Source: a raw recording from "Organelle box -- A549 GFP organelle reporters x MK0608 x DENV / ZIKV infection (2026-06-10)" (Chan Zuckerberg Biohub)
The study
Live A549 human lung adenocarcinoma cells, each well carrying one GFP organelle marker and one mCherry virus reporter, are imaged with or without dengue or Zika virus, and with MK-0608, an inhibitor of viral genome replication, or its solvent DMSO.

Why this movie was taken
It is one of 16 fields of the Zika virus plus MK-0608 (30 µM) condition, well D4; comparison wells are Zika with DMSO and uninfected cells with either treatment. Top left: GFP-SEC61B (endoplasmic reticulum), maximum projection that may not span the whole cell depth. Top right: label-free phase, one plane. Bottom left: mCherry pAL17, a ZIKV translocation sensor; from general knowledge, not the record, such sensors are anchored in the ER and move to the nucleus when cut by viral protease. Bottom right: merge, GFP green, mCherry magenta. Spinning-disk confocal, 0.352 µm per pixel, gamma 0.7, fixed contrast; bright parts can saturate. Four frames, at 0, 6, 12 and 18 h after the first; filming began a few hours after virus was added, dose not given. Cells can move, divide or detach unseen between frames. Bleaching, drift and focus are uncorrected. Fields of one well may overlap and are not independent replicates.

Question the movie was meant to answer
In virus-exposed, drug-treated cells, do the sensor's location and the ER's appearance change over 18 h, and in which cells?

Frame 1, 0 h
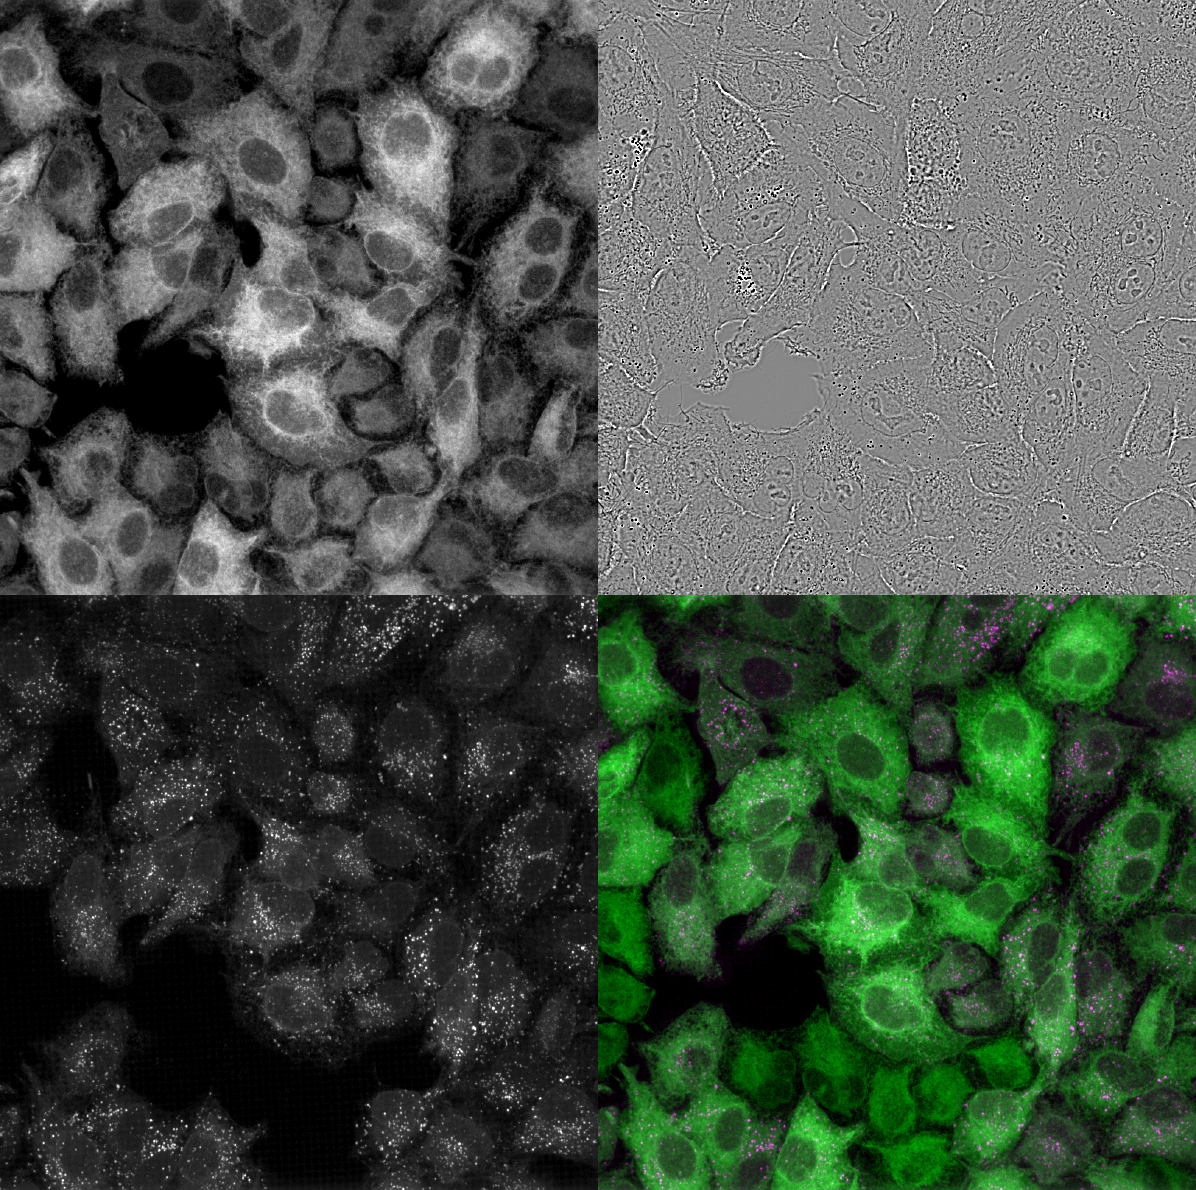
These A549 cells form a nearly confluent epithelial sheet with an open gap, and their ER is both the marked organelle and the place where Zika would replicate. SEC61B, a subunit of the translocon that threads new proteins into the ER, labels a fine network reaching the cell edges and continuous with the nuclear envelope. In flavivirus infections generally, the incoming RNA is translated at the ER into a polyprotein cut partly by the viral NS2B-NS3 protease, and replication remodels ER membranes. MK-0608, a nucleoside analogue, should block genome copying by the viral polymerase but not that first translation, so little protease is expected, and the sensor should mostly stay out of nuclei if the drug works.

At this point, a few hours after virus was added, no cell clearly shows nuclear sensor accumulation: nuclei are dim or similar to the cytoplasm. The smooth part of the sensor outlines the nuclear rim and the lacy cell margins as SEC61B does, which fits intact, ER-anchored sensor. Many bright puncta, often beside the nucleus, do not follow the network and are probably aggregates or lysosomal material. SEC61B levels vary widely between cells, but no cell shows an obvious compact ER mass. Several cells, including a group below the gap, carry SEC61B without detectable sensor, so they cannot report protease activity. Two cells appear binucleate, and a few others already have lobed nuclei. Infection itself is not visible here.

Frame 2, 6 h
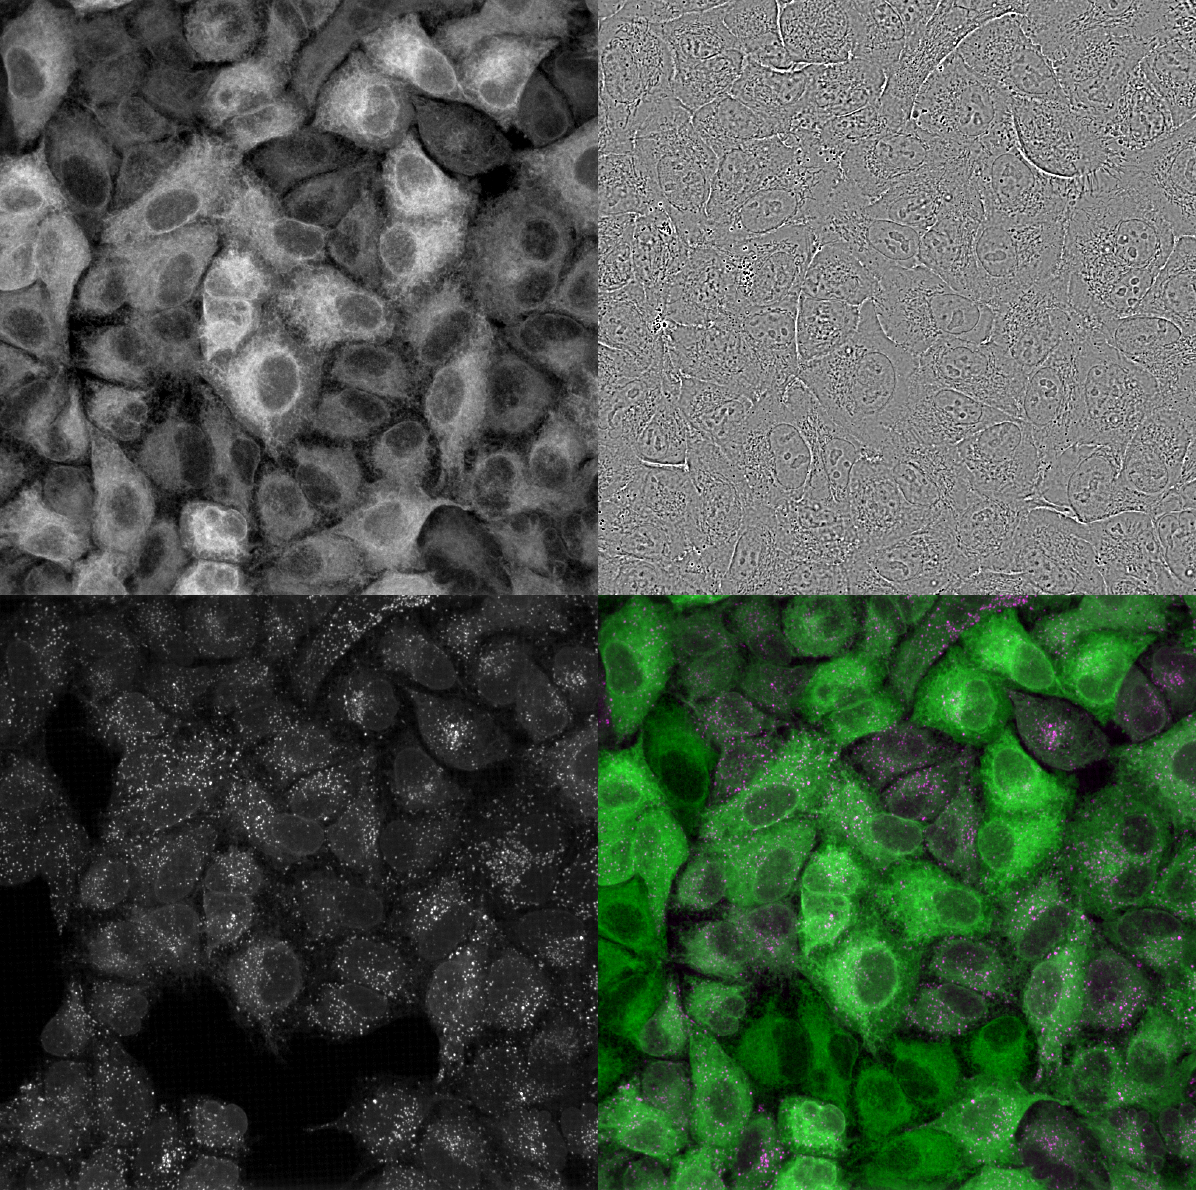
The sheet has mainly migrated, spread and probably divided over these 6 h, with no clear sign of viral protease activity. Neighbouring cells have closed the open gap: SEC61B-labelled ER and phase texture now cover it, and cells to its left converge toward a narrow junction. Some of the cells filling the space lack detectable sensor, so the dark area in the sensor channel is non-reporting cells, not empty substrate. Two small, tightly apposed SEC61B-rich cells near the centre, and another such pair near the bottom, are probably recent daughters, though no mitosis was captured.

The sensor remains weakly diffuse and punctate, and nuclei are mostly dim or similar to the surrounding cytoplasm, as at 0 h. SEC61B still forms a reticular network joined to the nuclear rim; its brighter, denser look in the small cells fits compact shape as well as any ER remodelling. Taken alone, this field looks like uninfected cells. In the vehicle-treated infected well, however, a subset of nuclei already holds smooth sensor at this time, and one of its fields shows compact ER masses too, so infection there is far enough along to be detected. MK-0608 is therefore probably holding back viral protein production here, with the caution that this compares single wells.

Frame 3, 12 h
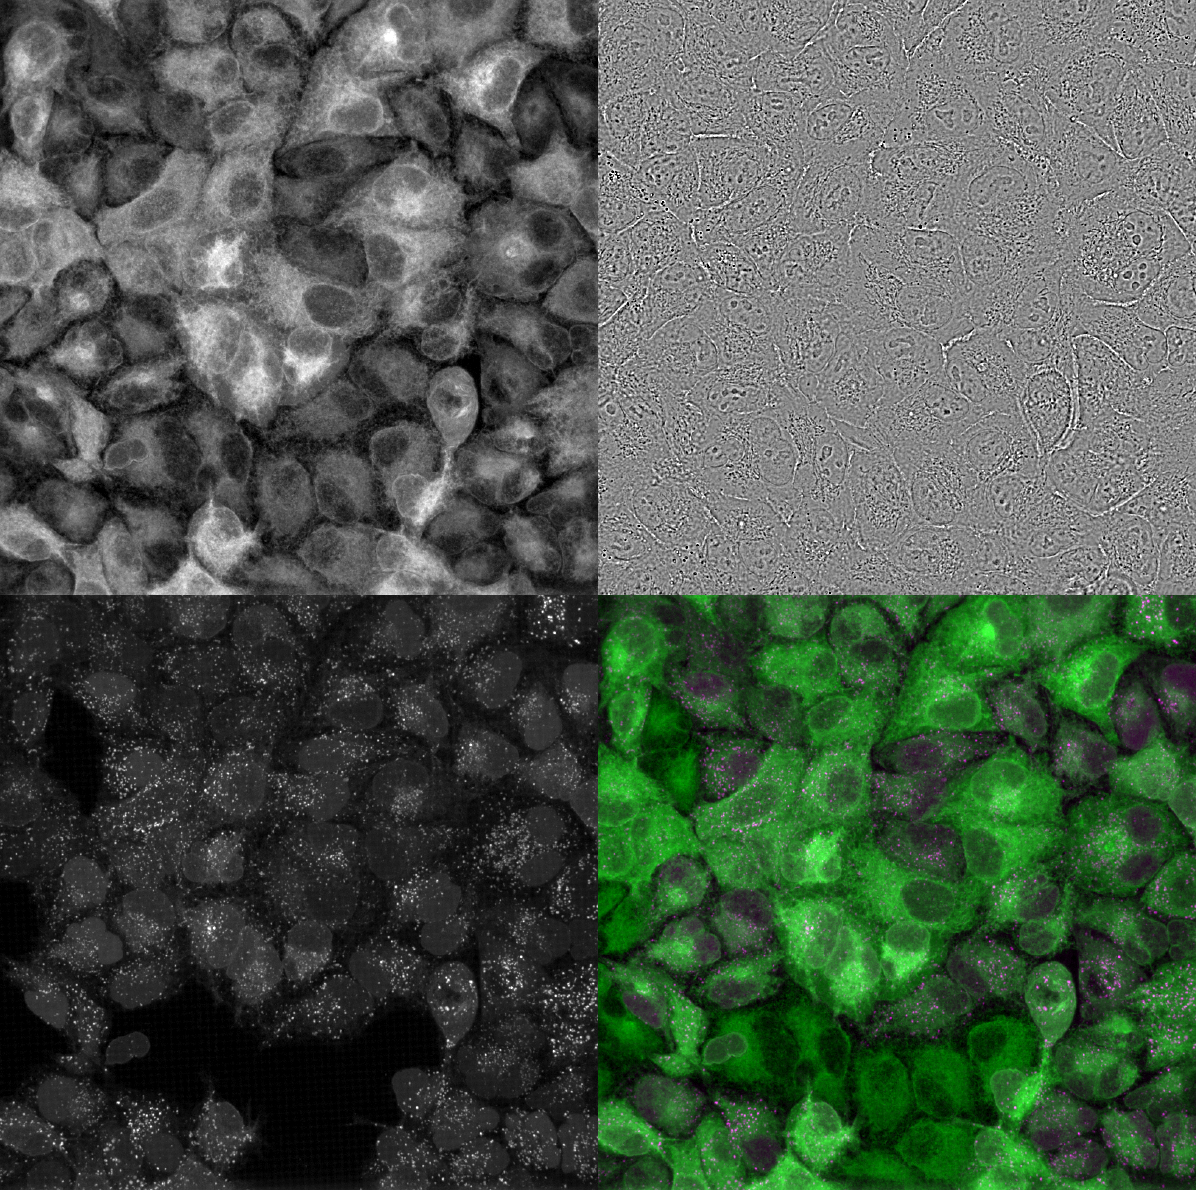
Viral protease now appears to be active in a subset of cells, so MK-0608 has slowed but not fully prevented viral protein production here. In many reporter cells the smooth nuclear sensor signal has risen to match or exceed the cytoplasm, as expected when NS2B-NS3 frees the ER-anchored sensor. The large binucleate cell on the right side of the sheet shows it best: the signal in both nuclei has about doubled since 6 h, while its puncta remain cytoplasmic. Uninfected cells with the same drug, or with vehicle, show no such rise, so leaky cleavage is an unlikely cause. Vehicle-treated infected cells are far ahead, with most reporter nuclei bright by now.

The ER is changing too. Several cells, including some near the centre, have gathered SEC61B into a dense mass beside the nucleus, and the binucleate cell has a small ring-like focus in the cytoplasm flanking its two nuclei. Zika is known to cluster ER into perinuclear replication compartments (PMC10754076), and such masses do not build up in the uninfected fields, so remodelling linked to infection is the likeliest reading. Not every cell with nuclear sensor has such a mass, and cells lacking sensor remain uninformative. Residual genome copying or translation of incoming genomes could supply the protease.

One cell has rounded into a pear shape with a thin tail and is probably in mitosis: it has no smooth nuclear outline, and layered ER surrounds a ragged central patch, presumably chromosomes, that excludes both markers.

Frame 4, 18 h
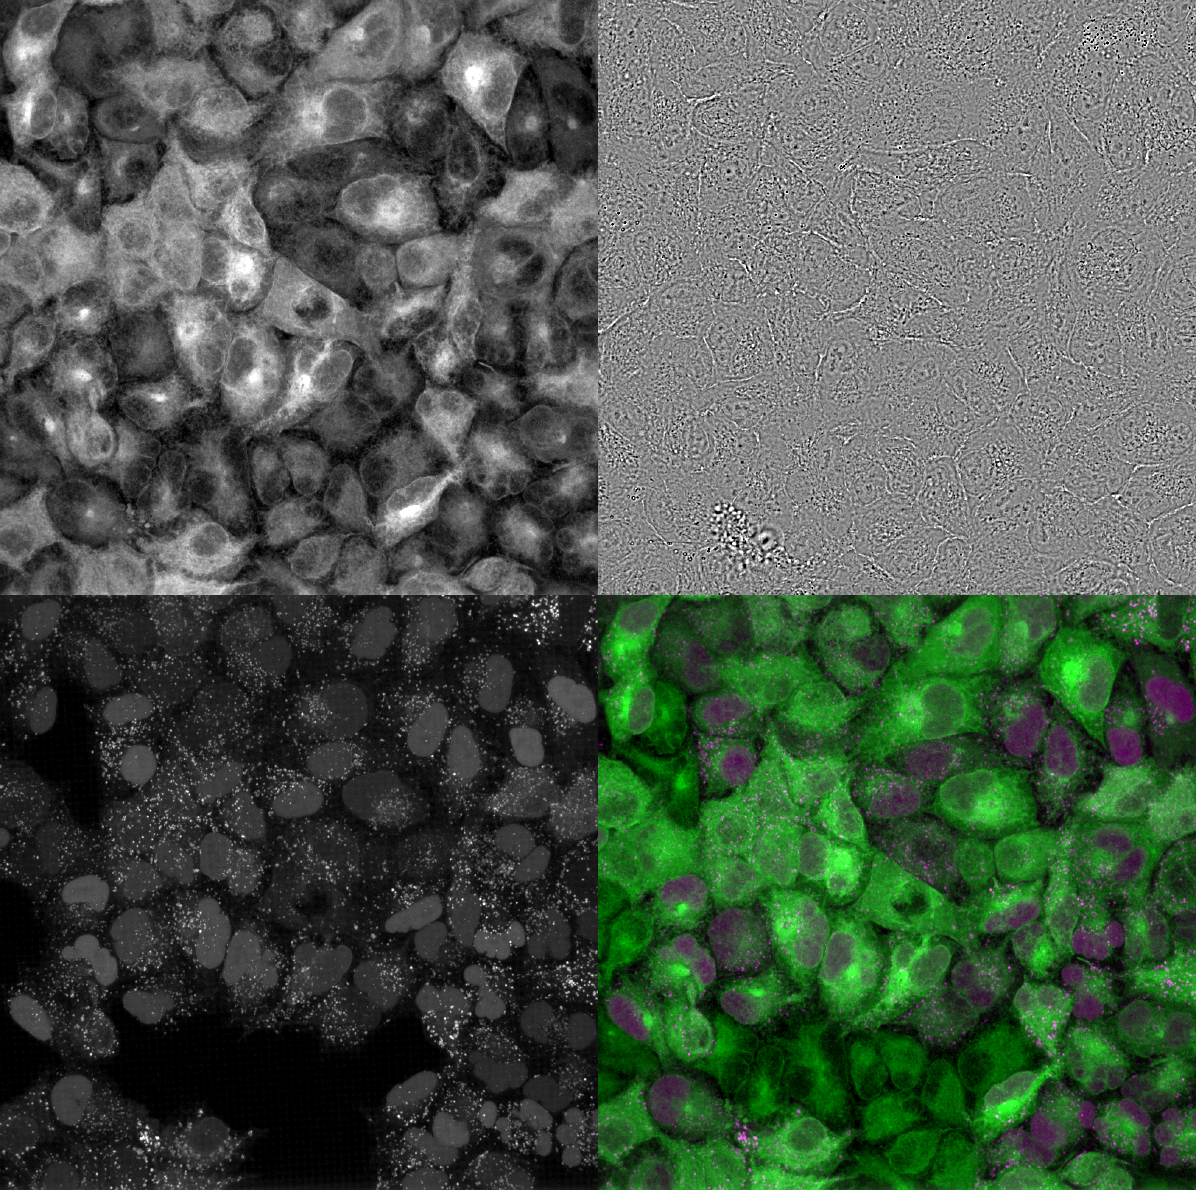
Cleavage of the sensor is now widespread, strengthening the case that Zika protease is active despite MK-0608. Smooth nuclear signal clearly exceeds the cytoplasm in many reporter cells, far more sharply than at 12 h, typically by two- to fivefold, including both nuclei of the right-hand binucleate cell, now about three times as bright as at 6 h. Sensor total hardly rises and its ER-like pattern fades, so the protein has moved and not merely been made in larger amounts. Uninfected wells show neither nuclear sensor nor new ER masses at this time, while vehicle-treated infected cells had about this many bright nuclei by 12 h. The drug has therefore probably delayed infection by several hours without stopping it.

The response is uneven, with some reporter nuclei still only slightly above their cytoplasm. One central cell with a dark core is not simply an unresponsive cell: it lacks a nuclear outline, and a ragged crescent excluding both markers lies inside layered ER, so it is probably in mitosis, when freed sensor would not be held in a nucleus. Several nuclei are lobed or clustered, perhaps from abnormal division or pressure from nearby ER, although a few were lobed already at 0 h.

SEC61B has gathered into compact, bright masses beside nuclei in more cells, often those with nuclear sensor, while their peripheral network persists. This fits ER remodelling around viral replication. Most sensor-negative cells in the lower patch lack such masses, though their infection status is unknown.

Fragmented material near the bottom could be from a cell that died nearby or debris that settled there. A cell with two small, sensor-bright nuclei now occupies the place of the pear-shaped cell, consistent with division of its nucleus but not followed directly.

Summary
Zika RNA is translated at the ER, and its NS2B-NS3 protease should cut the ER-anchored sensor and release mCherry to the nucleus. MK-0608 should block genome copying but not translation of incoming RNA. At 0 and 6 h, reporter nuclei are mostly dim or similar to the cytoplasm, part of the sensor follows the ER, and SEC61B forms a reticular network continuous with the nuclear envelope. The sheet is otherwise active: by 6 h neighbouring cells have closed its gap, and tight pairs suggest recent divisions. At 12 h, nuclear sensor rises modestly in a subset of cells, and some gather SEC61B into dense masses beside the nucleus. By 18 h, many reporter nuclei are two to five times brighter than their cytoplasm, and compact ER masses are more common, although peripheral network persists. One cell at 12 h and another at 18 h are probably in mitosis. Uninfected fields with drug or vehicle show neither change, and vehicle-treated infected fields show both sooner and more strongly. The simplest reading is infection delayed, not prevented, by the drug, but neither viral RNA nor viral protein is seen directly.

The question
Yes, both change. Sensor location is essentially unchanged from 0 to 6 h, shifts modestly at 12 h and strongly at 18 h, in many reporter cells across the sheet but not all; a second field of the same well does the same. The right-hand binucleate cell shows the shift most clearly, its nuclear signal doubling from 6 to 12 h and tripling by 18 h. ER masses appear at 12 h and spread by 18 h, often but not always in cells with nuclear sensor. The lower sensor-negative patch cannot report cleavage and mostly keeps a dispersed ER. Because one uninfected field per treatment lacks the shift, sensor leak or drug effect alone is unlikely, and infection is the likely cause. Two vehicle-treated infected fields reach a similar number of bright nuclei about 6 h earlier, so the drug probably slows infection. Each condition is a single well here, and 6 h gaps prevent following most cells.

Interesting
Several 18 h nuclei are lobed or clustered, and one group on the left surrounds a bright SEC61B focus. The ER mass may indent nuclei, or faulty division may have fragmented them; a few lobed nuclei at 0 h show that not all of this needs visible sensor release. Strong lobing also appears common in the vehicle-treated infected fields. DNA, lamin and viral-protein staining with frequent imaging would separate the causes.

Most lower sensor-negative cells lack ER masses, although one at the upper left possibly has one. Sensor expression might promote ER clustering, but uninfected sensor-positive cells do not build such masses, so it would need infection too; or that patch might be less infected. Confidence is low; compare infected and uninfected cells without sensor, staining for NS3 and double-stranded RNA.

Nuclear sensor strengthens late and unevenly. In Vero cells a drug of this structure works fully if added up to about 10 h after infection, when Zika RNA copying begins (PMC4862633), so breakthrough here may reflect incomplete polymerase block or protein made from incoming genomes. Cells could differ in viral entry, drug activation or sensor level; viral RNA labelling and a drug dose series, including MK-0608 triphosphate measurements, would test it. The dark-centred central cell at 18 h is poor evidence of resistance, because it is probably dividing.

